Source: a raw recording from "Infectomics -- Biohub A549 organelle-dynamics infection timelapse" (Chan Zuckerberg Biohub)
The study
The archive collects live 3D timelapses of A549 human lung adenocarcinoma cells carrying fluorescent reporters, uninfected or infected with Zika or Dengue virus, pairing label-free imaging with light-sheet fluorescence. With this marker there are 30 Zika fields (five wells) and 6 uninfected fields (one well); fields of one well can overlap.

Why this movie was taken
It is one Zika field (MOI 5) of that collection, not chosen for what it shows. Left panel: green = TOMM20 (mitochondria), magenta = pAL17 (viral infection reporter). The record does not explain how pAL17 works; from general knowledge, flavivirus sensors of this kind are anchored in the endoplasmic reticulum and move into the nucleus once the viral protease cuts them. Right panel: label-free phase of the same field, one plane. 61 frames, 30 min apart, 5 h to 35 h after infection, taking the archive's time as that of the first frame; 0.227 µm per pixel. Fluorescence is a projection that may miss part of the cells' depth, shown at gamma 0.7 and fixed contrast; the brightest parts can saturate. Bleaching, drift and focus are uncorrected. Virtual-stain channels are not shown.

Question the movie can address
Do the reporter's distribution and brightness, the mitochondria, and cell shape or number change over these 30 h, and if so when and in which cells?

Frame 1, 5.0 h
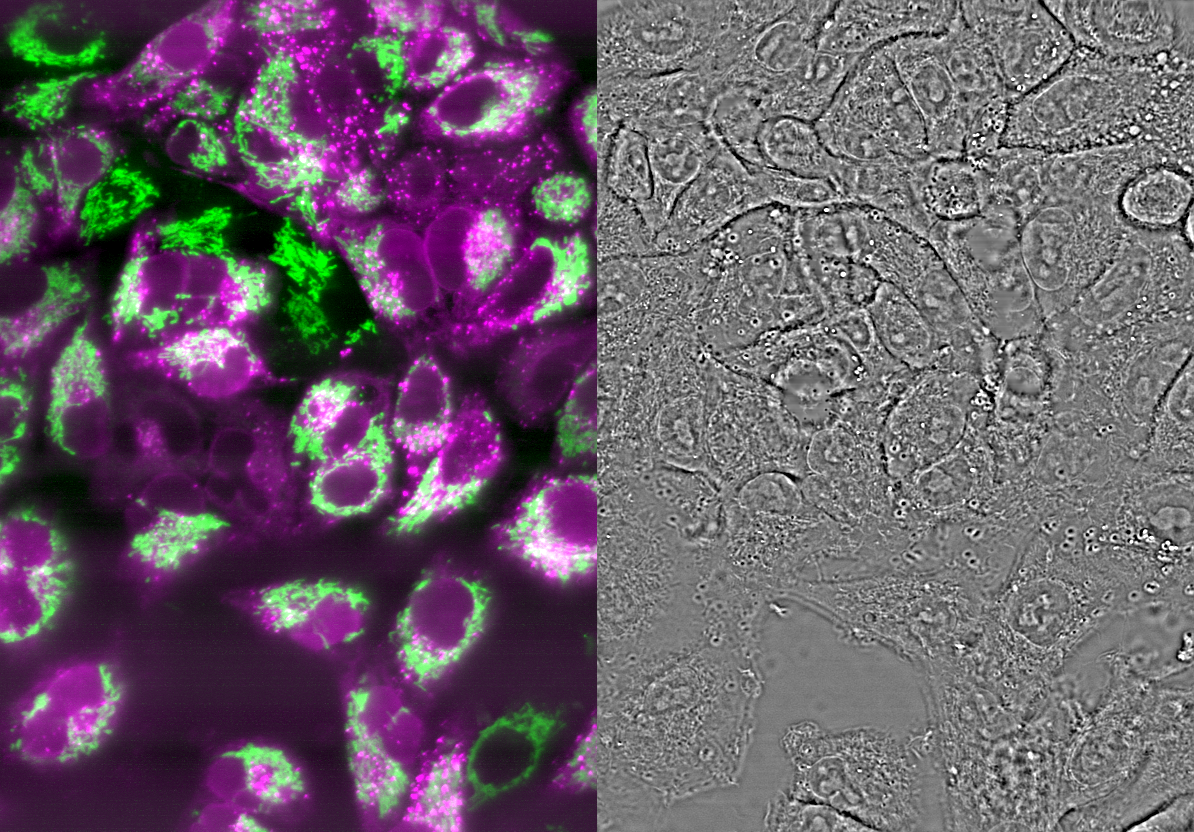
These are A549 lung epithelial cells, a spread, partly confluent sheet with cell-free gaps along its lower edge. TOMM20, an import receptor on the outer mitochondrial membrane, outlines each cell's mitochondria. They form threads and short rods packed around the nucleus, with no general collapse or fragmentation.

Zika is known to enter by endocytosis, translate its polyprotein on the ER and remodel ER membrane into replication sites. The viral NS2B-3 protease cuts that polyprotein and, if pAL17 works like similar sensors, would also free the reporter to enter the nucleus. The experiment can therefore ask which cells build up protease activity, and whether their mitochondria, shape or survival change.

At 5 h most cells carry pAL17 as perinuclear and scattered puncta plus a diffuse nuclear signal. Thin lines across some nuclei are probably folds of the nuclear envelope, which is continuous with the ER. Because protease is usually scarce this early, the nuclear signal is probably baseline leak or ER above and below the nucleus in the projection, so only a later rise would suggest cleavage. Expression is uneven, and a few cells show TOMM20 with almost no reporter; they could be infected without reporting it. Most cells remain flat and attached; the few rounded ones could be dividing or detaching.

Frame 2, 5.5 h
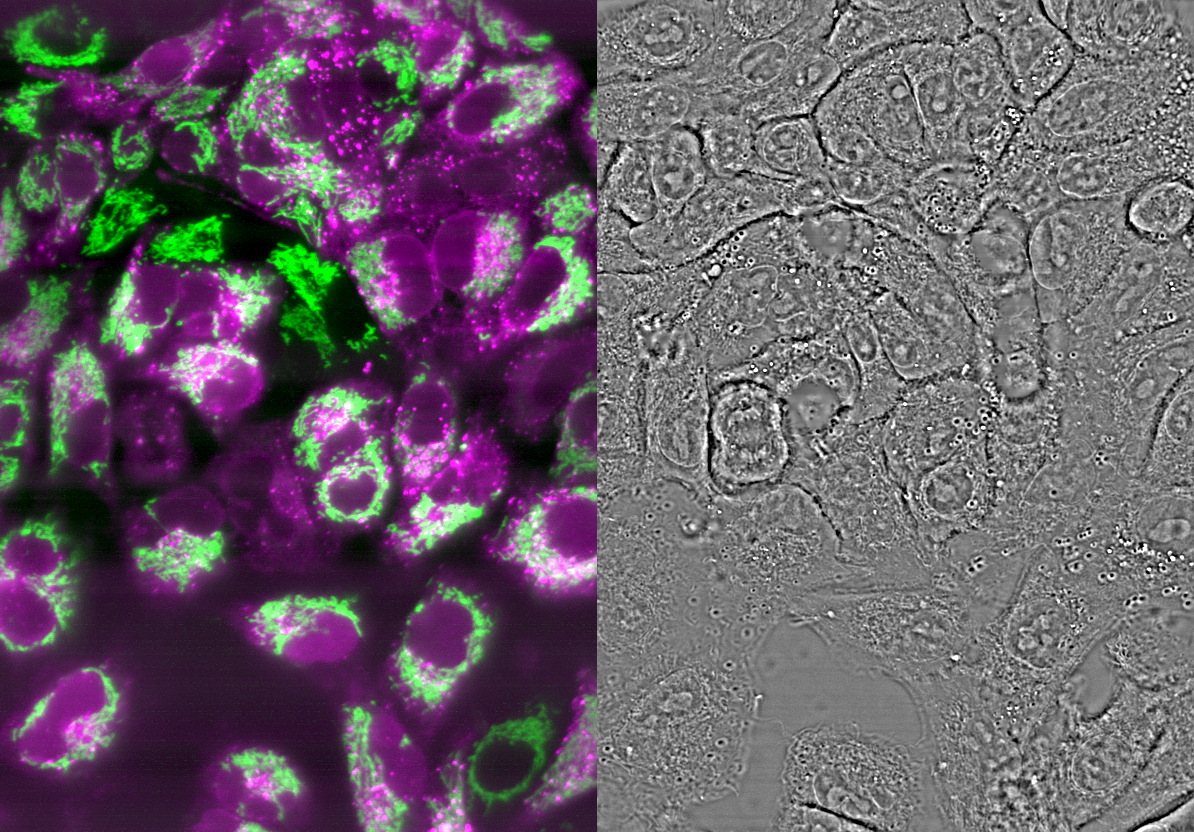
One cell left of centre has rounded up within this half hour, most likely to divide. At 5 h it was part of the flat sheet; now it has a thick, refractile border, a slight waist and banded contents, which suggests chromosomes separating, though two daughters are not yet resolved. Its pAL17 signal is dim, diffuse and punctate with no clear nuclear outline, as expected if the nuclear envelope has broken down. That mixing needs no viral protease, so mitotic cells should be left out when judging cleavage. Near the top of the sheet, a previously rounded cell looks flatter, so rounding here need not mean death.

Elsewhere nuclear pAL17 shows no clear rise, giving no sign of new protease activity. Mitochondria remain threadlike and shift around nuclei, as motor-driven transport and cell movement would produce. At least some strands crossing nuclei carry TOMM20, so they are mitochondria lying over or under the nucleus, not the envelope folds I suggested earlier.

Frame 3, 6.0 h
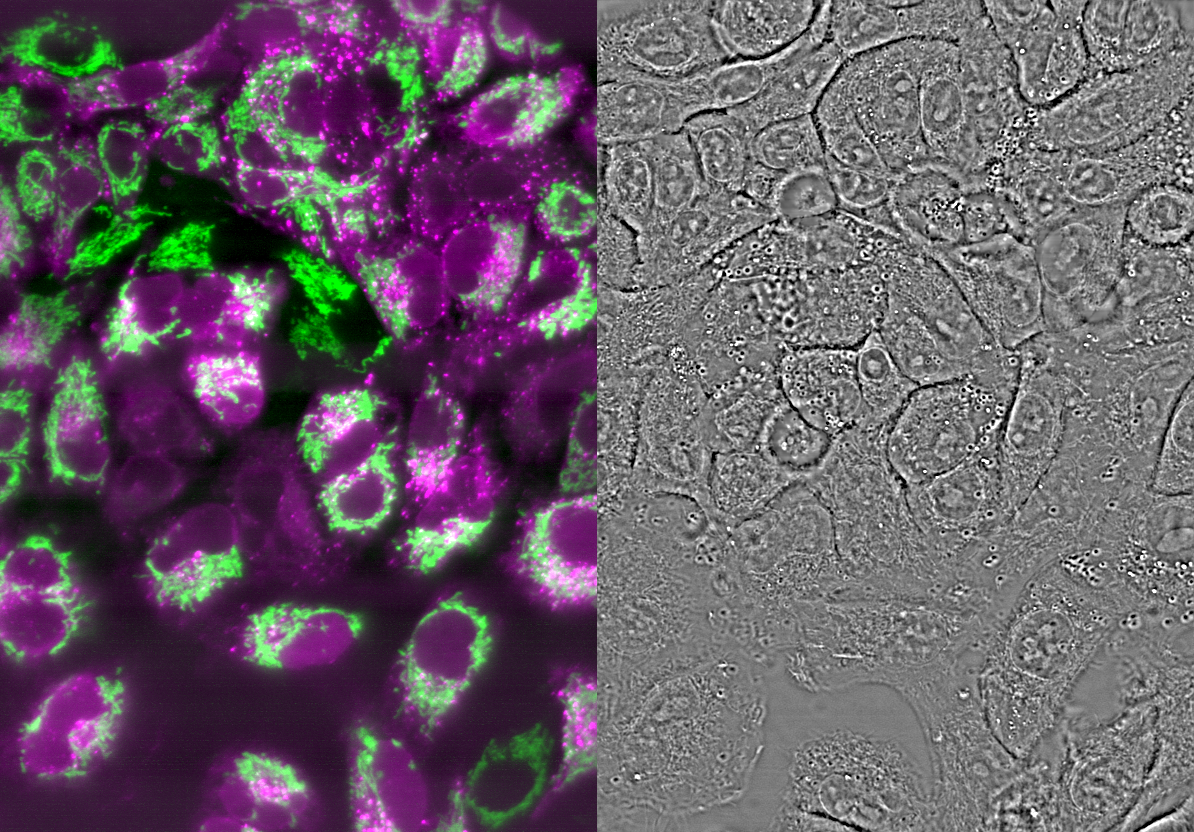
The cell that had rounded up has probably finished dividing. Its thick, refractile border is gone, and two dim, diffuse pAL17 regions now lie one above the other where the single cell was, with flatter outlines in phase. If so, this supports the earlier reading of separating chromosomes, and the daughters are already re-spreading as adhesions re-form and nuclear envelopes reassemble. Their faint TOMM20 leaves mitochondrial sharing between them unresolved. A mitosis completed at 6 h shows that this cell was still cycling, though not whether it was infected.

Just above this pair, a cell's mitochondria have shifted further across its nucleus, probably as the cell turned or contracted; they remain threads and rods. Refractile rounded bodies near the centre and upper sheet have changed position or focus; they could be loosely attached cells, so I would not count them as deaths.

Elsewhere nuclear pAL17 stays at its earlier uneven level, with reporter puncta still perinuclear, so there is still no sign of accumulating protease activity.

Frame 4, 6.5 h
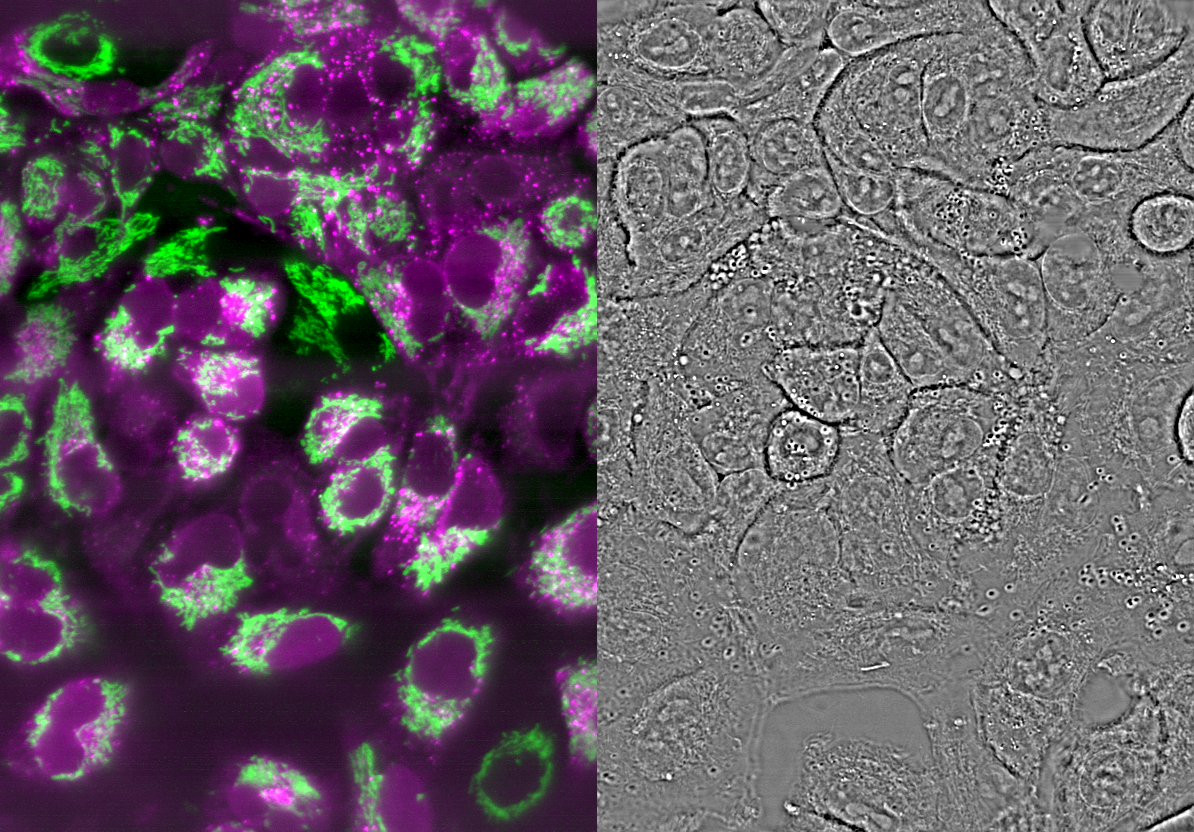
A small rounded cell left of centre has probably settled closer to the sheet rather than switched on its reporters. Phase already showed its round body at 6.0 h, with almost no fluorescence there. Now TOMM20 and pAL17 appear together at full strength, with mitochondria packed around an off-centre nucleus. Entering the projection's depth explains two unrelated labels arriving at once better than new synthesis does. The intact nucleus and mitochondria argue against a dying cell, so leaving these rounded bodies out of the death count looks right.

Near the right edge, another cell has rounded more fully, with a thicker border and compact mitochondria; it may be entering mitosis or loosening its adhesions. The rounded cell in the upper sheet has flattened again. The probable daughters stay dim, without clear nuclei.

Right of centre, one nucleus shows smoother pAL17 as puncta shift off it. That could simply be unmasked baseline, so it is worth following; other nuclei show no clear rise.

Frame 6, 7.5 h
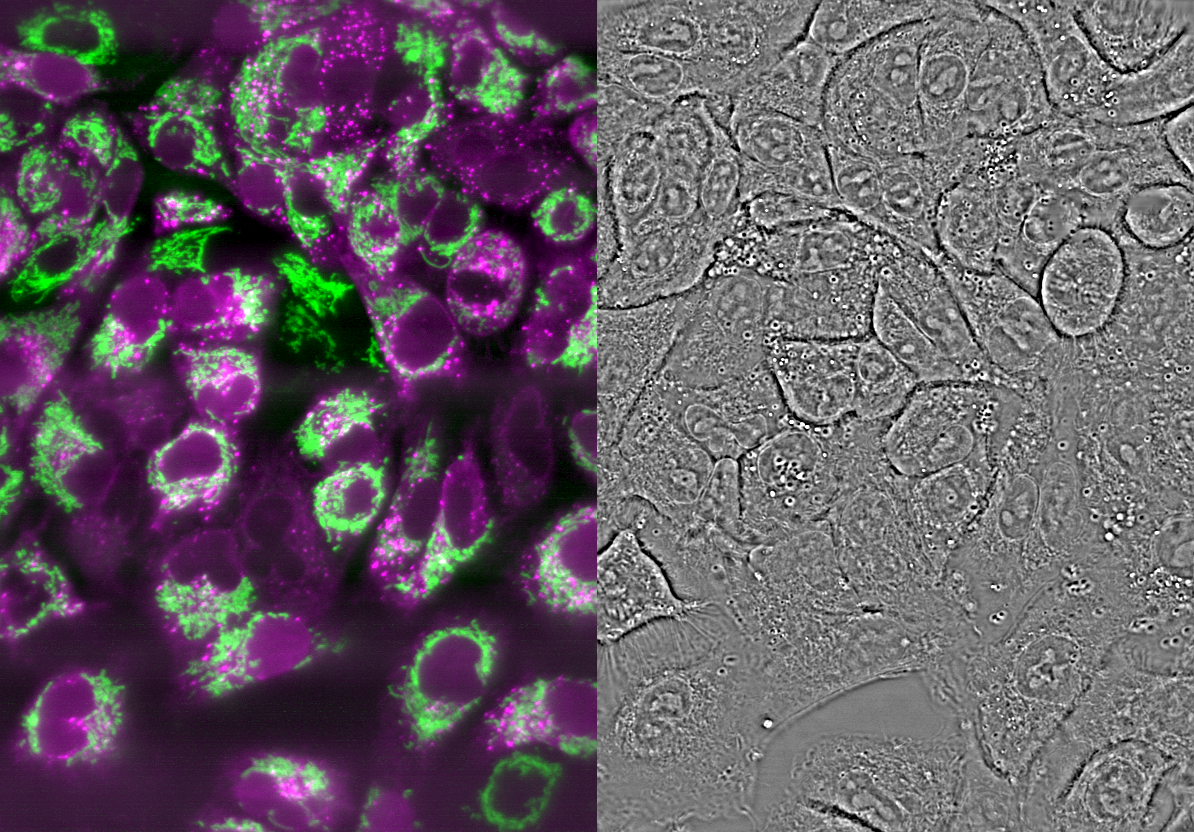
One cell right of centre has entered mitosis, and it is the cell I flagged at 6.5 h for its smooth nuclear pAL17. It was still flat with an intact nucleus at 7.0 h. By 7.5 h it is a thick-bordered oval in phase, its nuclear outline gone and a band across its middle excluding both labels. That band is probably condensed chromosomes aligned at metaphase, with mitochondria and reporter puncta pushed to either side. The earlier smooth signal therefore needs no protease cleavage; it was probably baseline reporter before envelope breakdown.

The small cell that settled left of centre has spread, losing its thick border as mitochondria open around a broader nucleus, which supports re-adhesion over death. The rounded cell near the right edge looks flatter, with no visible division. At the left edge, a cell has contracted, leaving fine strands that are probably retraction fibres; it may be migrating or starting to round.

Mitochondria elsewhere remain threads and rods, and no sustained nuclear pAL17 rise is evident.

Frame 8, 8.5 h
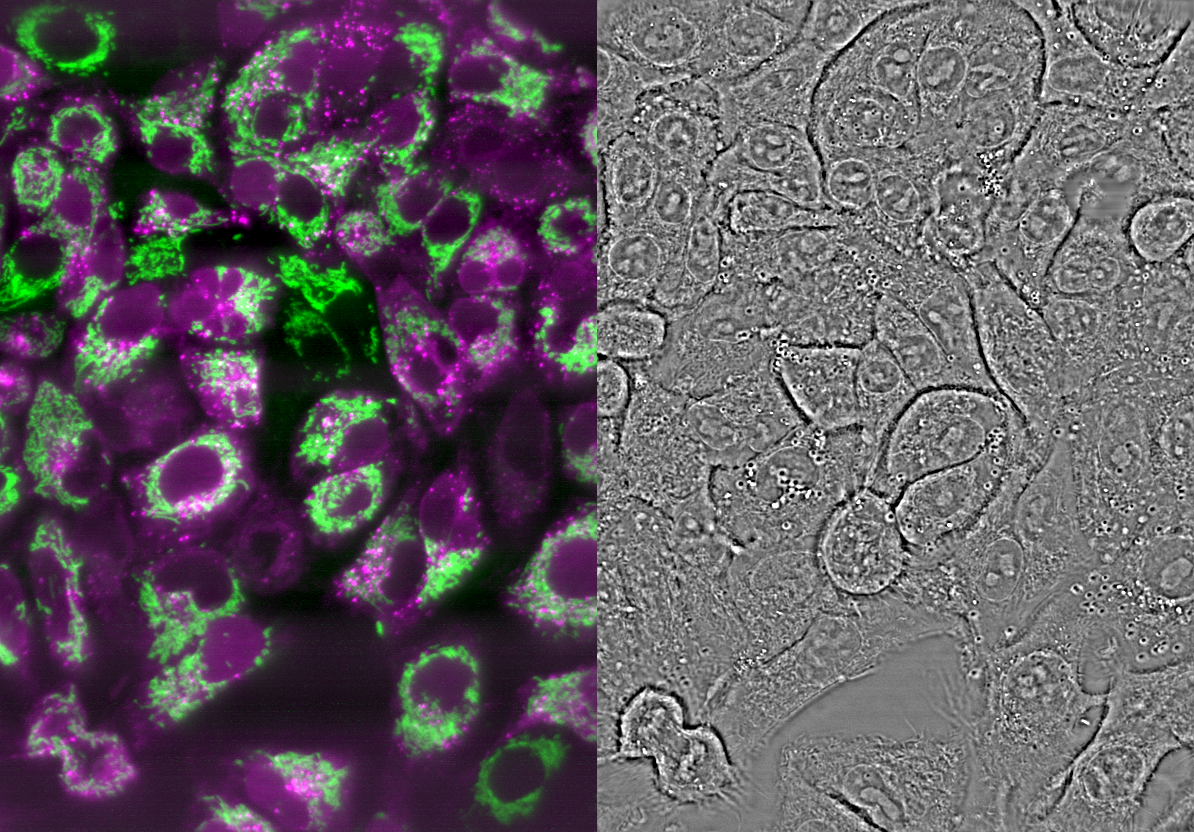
Cell division dominates this hour, so the sheet is still proliferating. The metaphase cell right of centre split by 8.0 h into two compact daughters, which have re-flattened by 8.5 h. Smooth pAL17 has reappeared in their small nuclei. Envelope reassembly can explain this, as reporter is trapped or re-imported and ER rewraps the chromatin, so new nuclear signal in fresh daughters is not evidence of protease cleavage.

At the lower left, a cell that was flat at 8.0 h is now a deeply waisted pair of lobes. This is probably cytokinesis, with the contractile ring pinching and TOMM20-marked mitochondria in both halves. Near the centre, a reporter-dim cell has just rounded up; a dark area inside its pAL17 is probably condensed chromosomes.

The contracted left-edge cell has spread again into an elongated shape, favouring movement over mitotic rounding.

Non-dividing cells keep threadlike mitochondria and show no sustained nuclear pAL17 rise, so infection has no visible signature yet.

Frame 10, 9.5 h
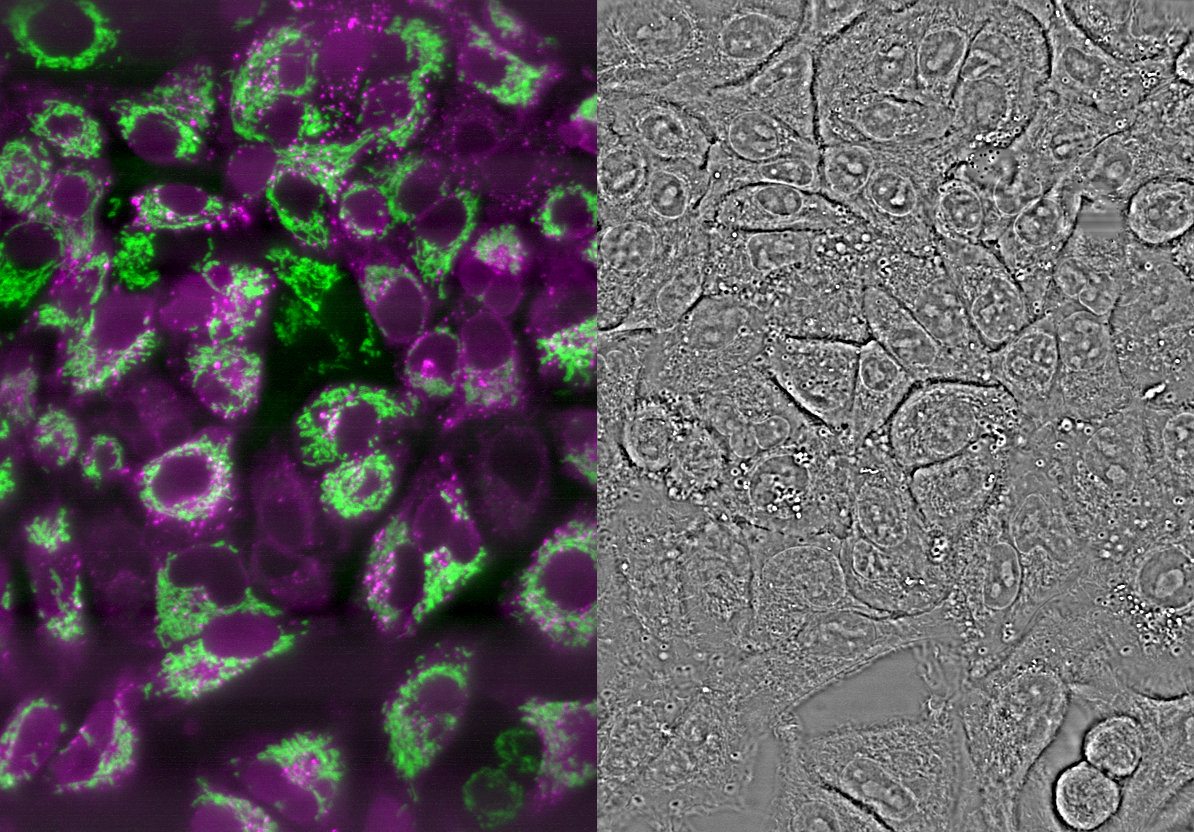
Division continues in at least five cells, so most of the change this hour is mitosis rather than infection. The waisted cell at the lower left has become two flat daughters, confirming cytokinesis. The reporter-dim rounded cell near the centre also yielded a flat pair, supporting metaphase at 8.5 h. At the left, a flat cell became a bow-tie by 9.0 h and two small daughters by 9.5 h, with TOMM20-marked mitochondria inherited by both but not obviously equally. Right of centre, another probably divided, leaving two compact cells with smooth nuclear pAL17.

At the lower right, a cell with TOMM20 but almost no reporter rounded by 9.0 h and is now two touching spheres. Its fainter TOMM20 probably reflects height beyond the projected depth, not mitochondrial loss.

Despite MOI 5, many cells can still complete mitosis, though their infection status is unknown. Non-dividing cells keep threadlike mitochondria and no sustained nuclear pAL17 rise.

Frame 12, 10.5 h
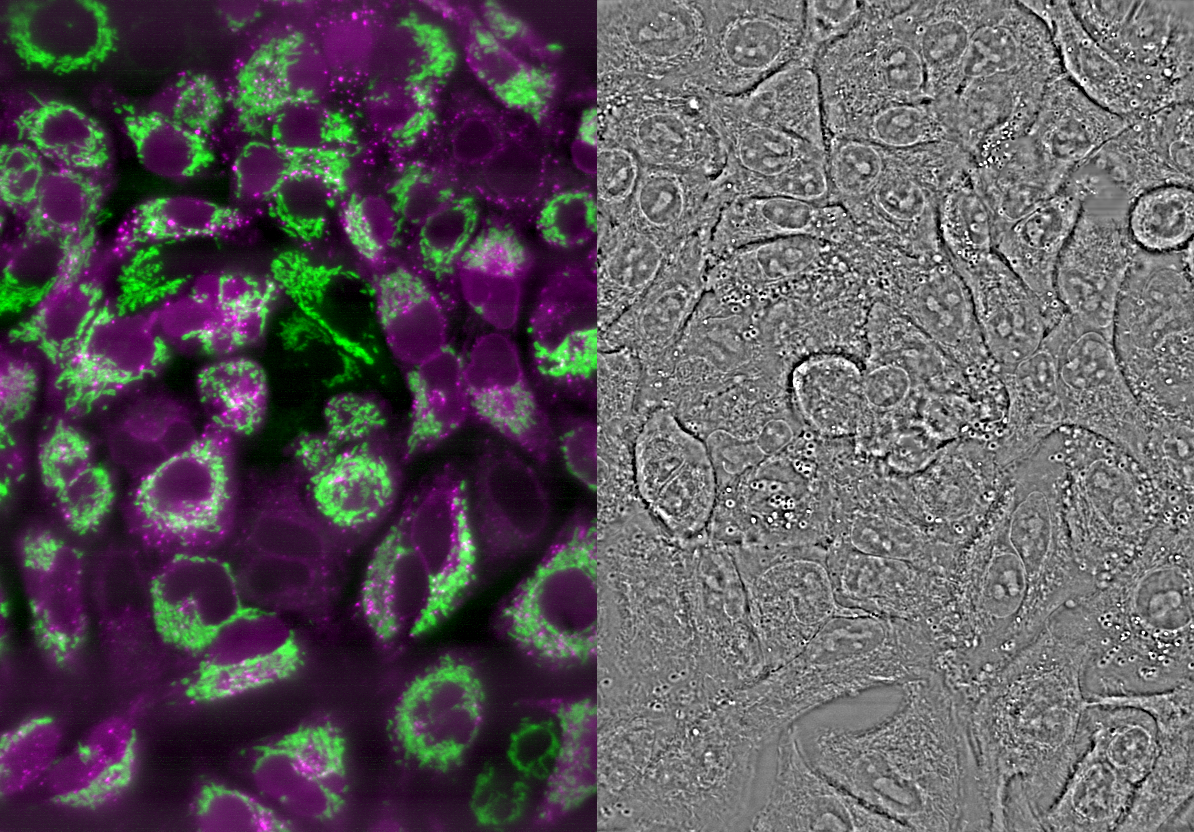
One cell just right of centre has rounded and then changed shape violently, either finishing mitosis or starting to die. It was attached with a clear nucleus at 9.5 h, and by 10.0 h it was a sphere with short mitochondria scattered through it and no clear nuclear outline. At 10.5 h its border is blebbed and its TOMM20 lies in two unequal groups. Cytokinesis with cortical blebbing is plausible, but two intact daughters re-spreading would be needed to exclude apoptosis. Left of it, another cell is rounding, with a thick border and mitochondria spread across its body, so it may be entering mitosis.

The two spheres at the lower right are flattening, and TOMM20 now rings at least one nucleus more clearly, supporting height rather than mitochondrial loss. The small left-hand daughters have enlarged while still sharing a boundary. In the reporter-poor cell above centre, mitochondria have aligned into a long strand, probably along microtubules. Nuclear pAL17 still shows no sustained rise.

